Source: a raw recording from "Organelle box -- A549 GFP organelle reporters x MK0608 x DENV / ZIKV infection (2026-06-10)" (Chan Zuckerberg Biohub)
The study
Live human lung adenocarcinoma A549 cells carry one GFP organelle marker and one mCherry virus reporter. They are left uninfected or infected with dengue or Zika virus, with MK-0608 (a chemical inhibitor of viral genome replication) or its solvent DMSO, and imaged in 3D on a spinning-disk confocal.

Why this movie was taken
It is one field of the dengue plus DMSO condition (well C3, 11 fields with this marker); fields of a well may overlap. Top left: GFP-G3BP1, a stress granule marker, as a maximum projection that may not span the cells' depth. Top right: label-free phase, one plane. Bottom left: mCherry pAL40, a dengue sensor; from general knowledge, such sensors are anchored in the endoplasmic reticulum and move to the nucleus once the viral protease cuts them. Bottom right: merge, GFP green, mCherry magenta. Four frames, 6 h apart; filming began a few hours after virus was added, dose not given. 0.352 µm per pixel; fluorescence reduced in size, gamma 0.7, bright parts can saturate. No correction for bleaching, drift or focus. Cells can move, divide or detach unseen between frames.

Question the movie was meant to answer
How do the G3BP1 marker, the sensor and the cells look over 18 h with dengue virus and no drug, and does anything change?

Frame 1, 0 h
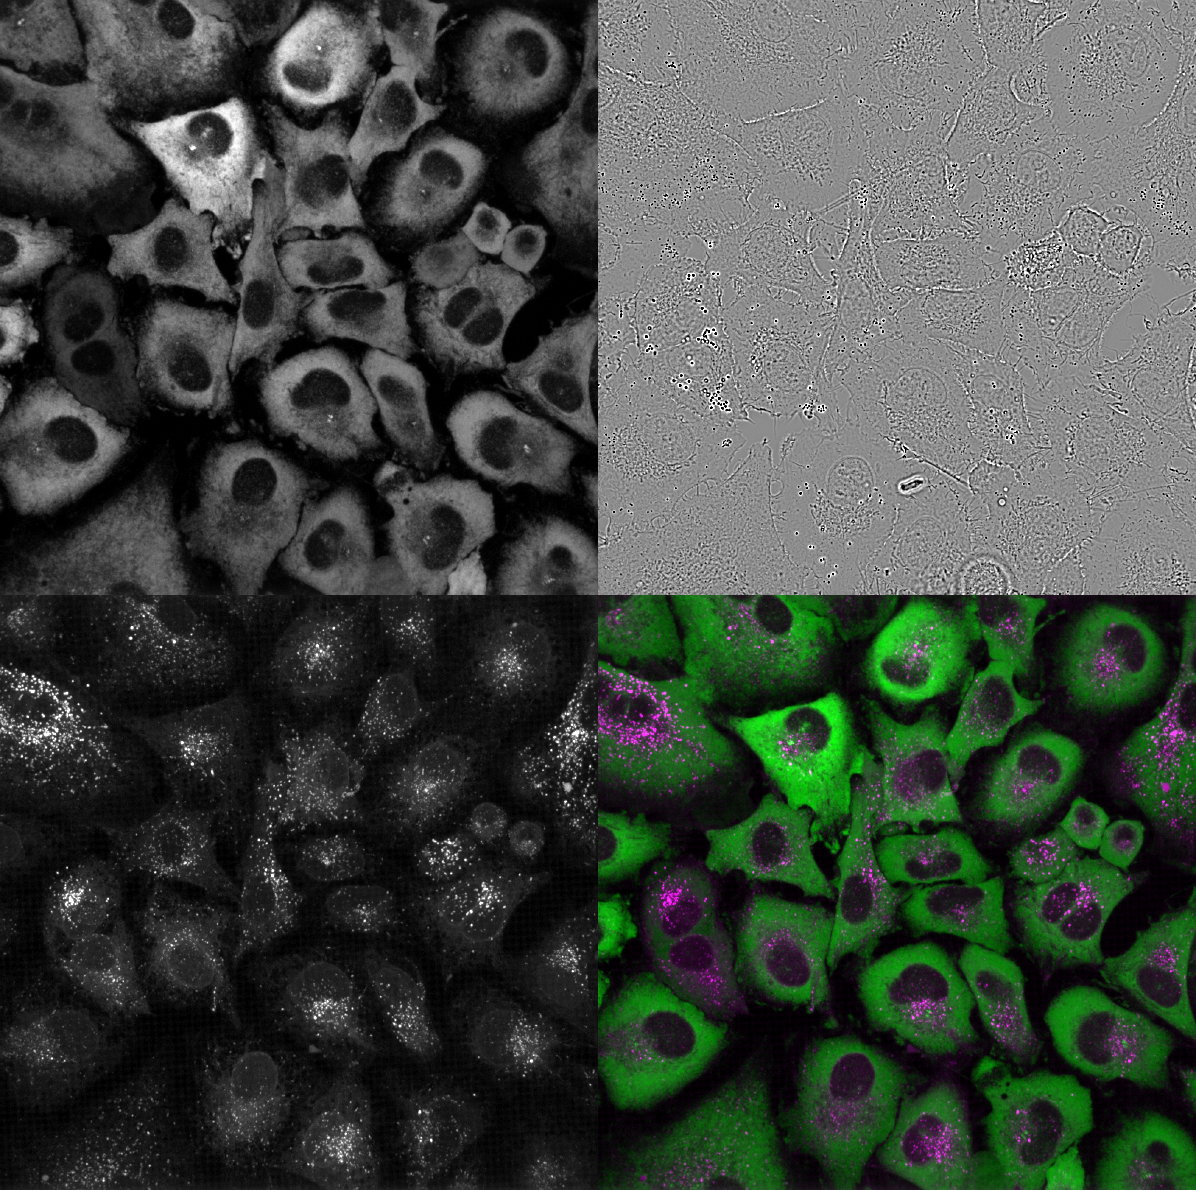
These A549 lung epithelial cells are at the start of a contest between dengue virus and the host's control of translation. Dengue enters by endocytosis, and its RNA genome is translated at the endoplasmic reticulum into one polyprotein that the viral NS2B-3 protease helps cut, before replication in remodelled ER membranes. The same protease should free the ER-anchored sensor to enter the nucleus. G3BP1, a cytosolic RNA-binding protein, condenses with stalled mRNAs into stress granules when translation initiation is blocked; in other work, flaviviruses often suppress this response. With only DMSO present, replication is not inhibited.

For now, neither reporter shows an established infection. G3BP1 is spread through the cytoplasm and excluded from nuclei, with only a few small bright foci in some cells, too sparse to indicate a general stress response. The sensor faintly outlines nuclear envelopes, as an ER protein would, and no nucleus clearly stands out above its cytoplasm. Its bright perinuclear puncta are probably lysosomes or other vesicles holding turned-over mCherry, which resists degradation. Virus may already be inside, with too little protease to detect. Most cells are spread and attached; two small, rounded neighbours with separate nuclei are probably recent daughters.

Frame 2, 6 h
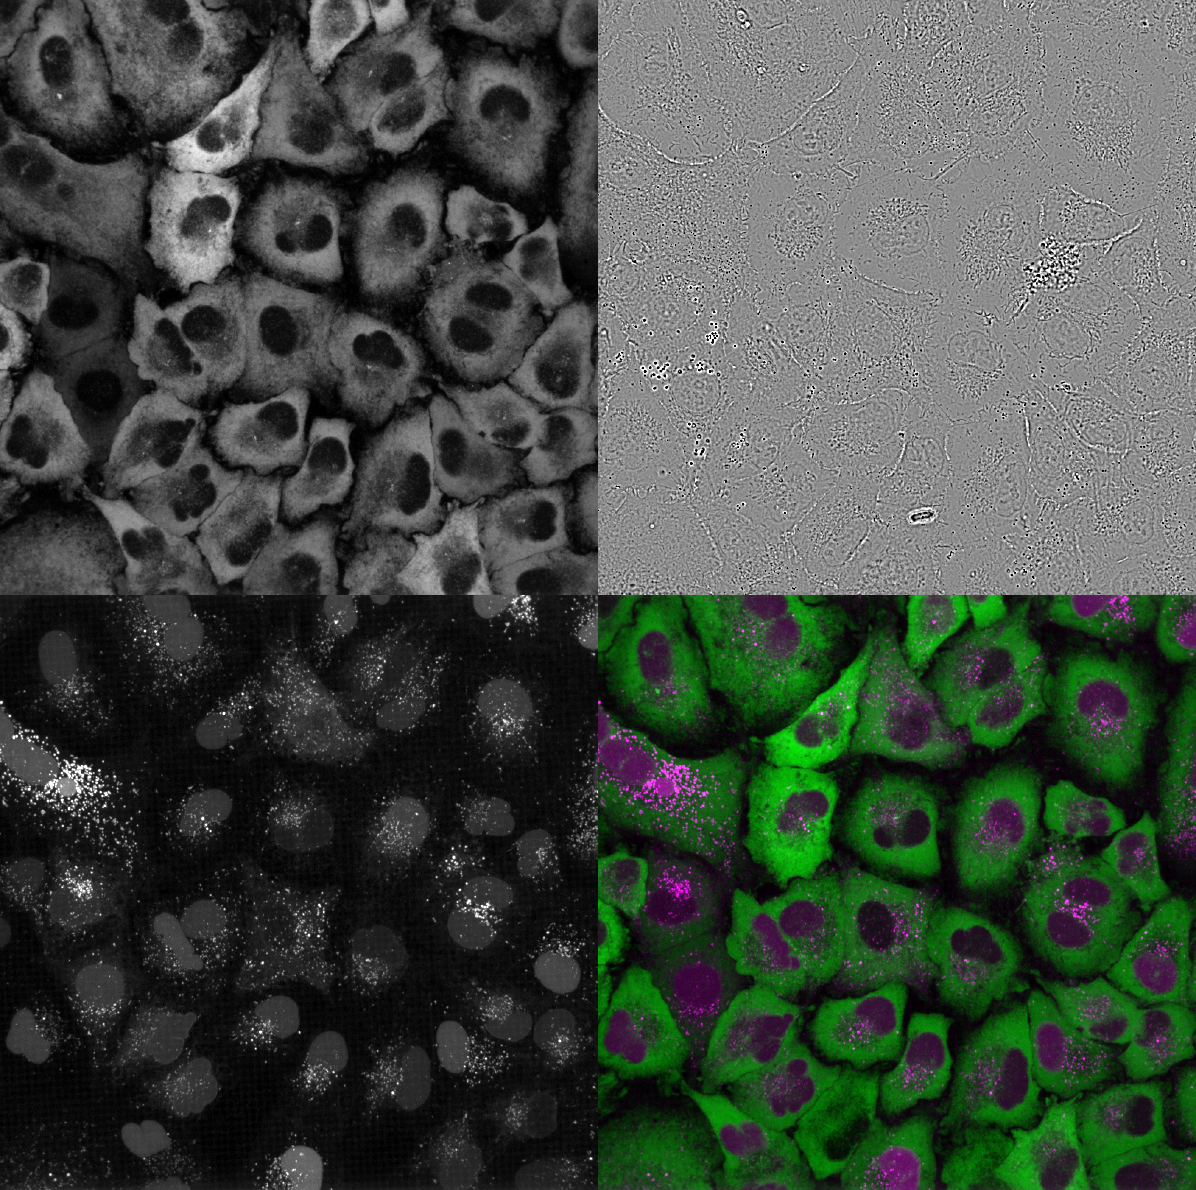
Dengue protease has probably become active in most of these cells: the sensor, which only outlined nuclei at 0 h, now fills them. This fits translation of the viral polyprotein at the ER, with NS2B-3 cutting the sensor's anchor so the freed mCherry can be imported. Both nuclei of the binucleate cell are filled, as expected if they share one cytoplasm. Infection is uneven, though. One central cell keeps a dark nucleus and ER-like sensor while its neighbour's nucleus is bright, suggesting cell-by-cell cleavage rather than a general sensor leak; it may be uninfected or simply later. The perinuclear puncta persist, supporting the idea of turned-over mCherry.

G3BP1 remains diffuse with only rare foci, so protease activity has not brought widespread stress granules. Either translation is not strongly blocked or the virus suppresses assembly; this marker cannot distinguish them. The cells remain attached, and the two small rounded cells appear to have spread. Several nuclei are lobed, but some already were at 0 h.

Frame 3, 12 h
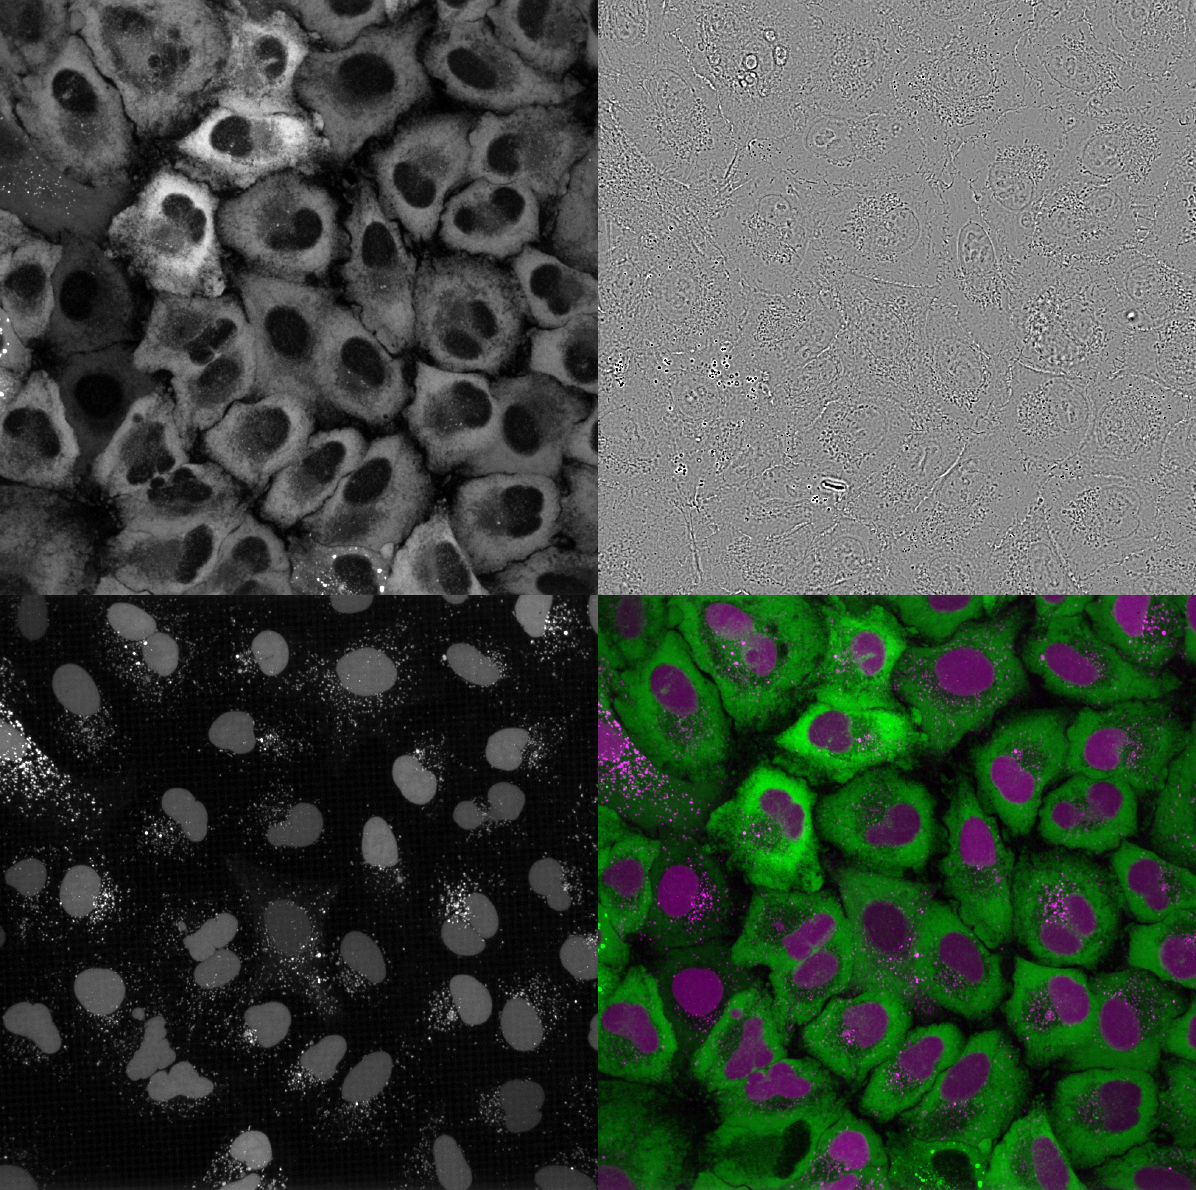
Cleavage of the sensor has probably spread to nearly every cell that expresses it. Nuclei are almost twice as bright as at 6 h, while the ER-like haze in the cytoplasm has fallen by more than half, as expected if continued dengue protease activity is depleting the anchored pool. The perinuclear puncta have begun to thin too. The central cell that kept a dark nucleus at 6 h now has a moderately filled one, with some reticular sensor left. This supports the earlier guess that it was later rather than uninfected.

G3BP1 has condensed in a small minority, so translation initiation is probably blocked there. One cell at the lower edge holds many large, bright condensates around its nucleus but shows almost no sensor, so its infection status cannot be read. Others do show cleavage: a cell cut by the left margin has large condensates beside a dimly sensor-filled nucleus, and the large sensor-rich cell at the upper left carries about 50 small foci, most of them not on sensor puncta. Stress granules can thus accompany protease activity, although most sensor-positive cells still keep G3BP1 diffuse and remain attached. The binucleate cell near the upper edge has accumulated several large vacuoles that exclude G3BP1, possibly an early sign of damage.

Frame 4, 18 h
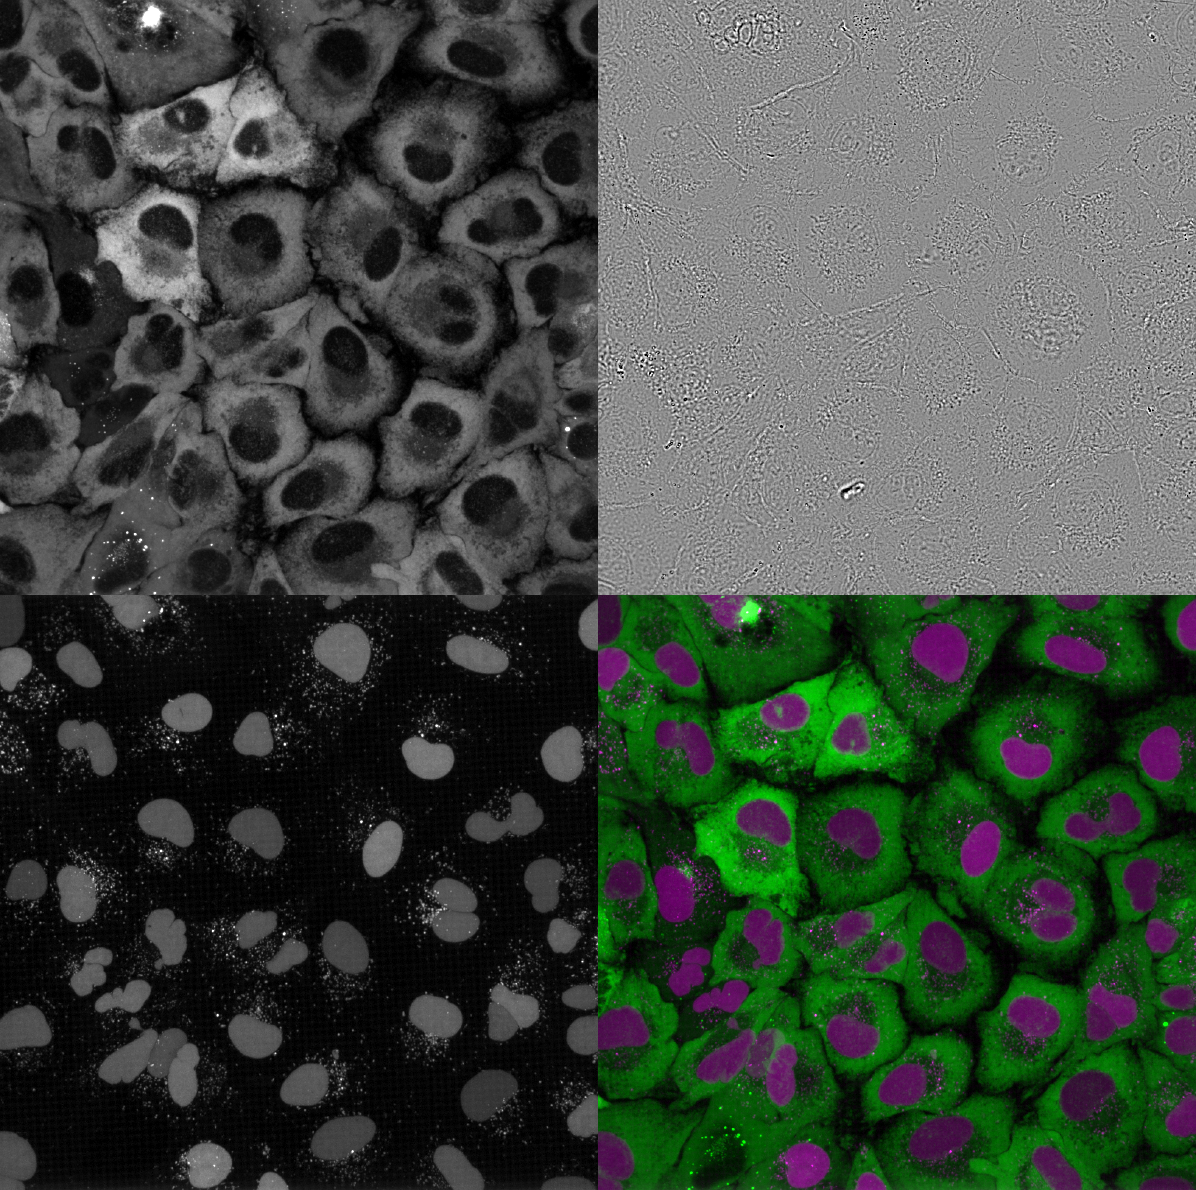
Sensor cleavage now looks close to complete: nuclear mCherry remains in nearly every reporter-expressing cell, little brighter than at 12 h, and no cell clearly keeps the reticular ER pool. Dengue protease has probably exhausted its anchored substrate, so the sensor can no longer report how far infection advances. Infection is the likely cause: in two uninfected fields of this experiment nuclei never filled and the ER haze persisted for 18 h, and in a dengue field with MK-0608 filling lagged and some cells stayed ER-like.

Visible G3BP1 foci remain limited to about half a dozen cells. The granule-rich cell near the lower edge is probably not the one seen at 12 h, but a neighbour whose G3BP1 was then diffuse. Its nucleus lacks sensor, so infection is unreadable, but cells at the right margin and lower left have foci beside sensor-filled nuclei. The lower-left pair is probably newly divided: one G3BP1-dim cell with a round nucleus has been replaced by two dim cells whose small, lobed nuclei hold nearly equal amounts of sensor. The vacuolated, sensor-positive cell at the upper edge has gained a large G3BP1 mass and small foci beside its nucleus, probably a coalesced or aggregated condensate.

Most sensor-positive cells keep G3BP1 diffuse and stay attached, consistent with viral suppression of the stress response. However, many more sensor-positive cells form granules by this time in neighbouring fields of the same well, so any suppression is incomplete.

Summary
Dengue's RNA is translated at the endoplasmic reticulum, where viral protease should release the ER-anchored sensor into the nucleus. Host G3BP1 can gather stalled mRNAs into stress granules if translation initiation is blocked. At 0 h, these A549 cells kept G3BP1 diffuse, and the sensor faintly outlined nuclei without filling them. By 6 h it had entered most nuclei, probably through protease cleavage, although timing varied: a central cell still had a dark nucleus beside ER-like signal. By 12 h that nucleus was moderately filled, nuclei elsewhere were almost twice as bright, and the cytoplasmic haze had fallen by more than half. By 18 h nearly every reporter-expressing cell had a nuclear sensor, with little visible ER pool left. G3BP1 stayed diffuse in most cells, but a few held condensates at 12 h and about half a dozen at 18 h, some with sensor-filled nuclei and two near the lower edge with almost no sensor. Most cells stayed spread and attached, though one became vacuolated and gained a large G3BP1 mass. Sensor cleavage thus preceded a late, patchy stress-granule response.

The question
Largely answered. The sensor changes clearly: ER-like at 0 h, nuclear in most cells at 6 h, and in nearly all expressing cells at 12 and 18 h. G3BP1 changes in a minority, from 12 h. The cells move, change neighbours and at least one probably divides, but the layer persists without obvious mass death.

Comparison fields point to dengue as the cause. In two uninfected fields, one with DMSO and one with MK-0608, nuclei stayed unfilled and the ER haze persisted for 18 h. In one dengue field with MK-0608, filling lagged and was incomplete at 18 h, as expected if slower replication yields less protease; one such field cannot show how variable that delay is.

The movie cannot measure viral replication, or distinguish suppressed granule assembly from translation that was never strongly blocked. Granules that form and dissolve within 6 h would be missed.

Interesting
1. Granules come late and cell by cell, hours after the sensor enters nuclei. This field understates them: in two other fields of the same well many sensor-positive cells, about a dozen in one, hold granules or large perinuclear G3BP1 masses at 18 h; no such granule-rich cells were seen in the two uninfected fields. In A549 cells infected with dengue virus 4, PKR-dependent eIF2α phosphorylation appeared after 12 h and peaked at 24 h [PMC10653888], so PKR may eventually overcome viral suppression. Moderate confidence for the timing, low for the cause; same-well fields are not independent. Staining for phosphorylated eIF2α, viral RNA and eIF3, and PKR-deficient cells, would test it.

2. Perinuclear sensor puncta cover about half as much area at 18 h as at 0 h while nuclei brighten; they do not decline in the uninfected fields, so bleaching alone is unlikely. Cleavage may divert mCherry from ER turnover into the nucleus, away from lysosomes. Moderate confidence, because focus and loss of bright cells also contribute. LAMP1 co-imaging and a protease-resistant sensor would test it.

3. One G3BP1-dim cell at lower left probably divided after cleavage: its round, sensor-filled nucleus at 12 h is replaced at 18 h by two small, lobed nuclei in G3BP1-dim cells, with near-equal sensor and a few G3BP1 foci. Protease activity would then not have stopped the cell cycle. Moderate confidence. Lobed nuclei also occur without virus, so their shape need not be viral damage. Imaging every 10 minutes with a DNA label, with and without virus, would decide.

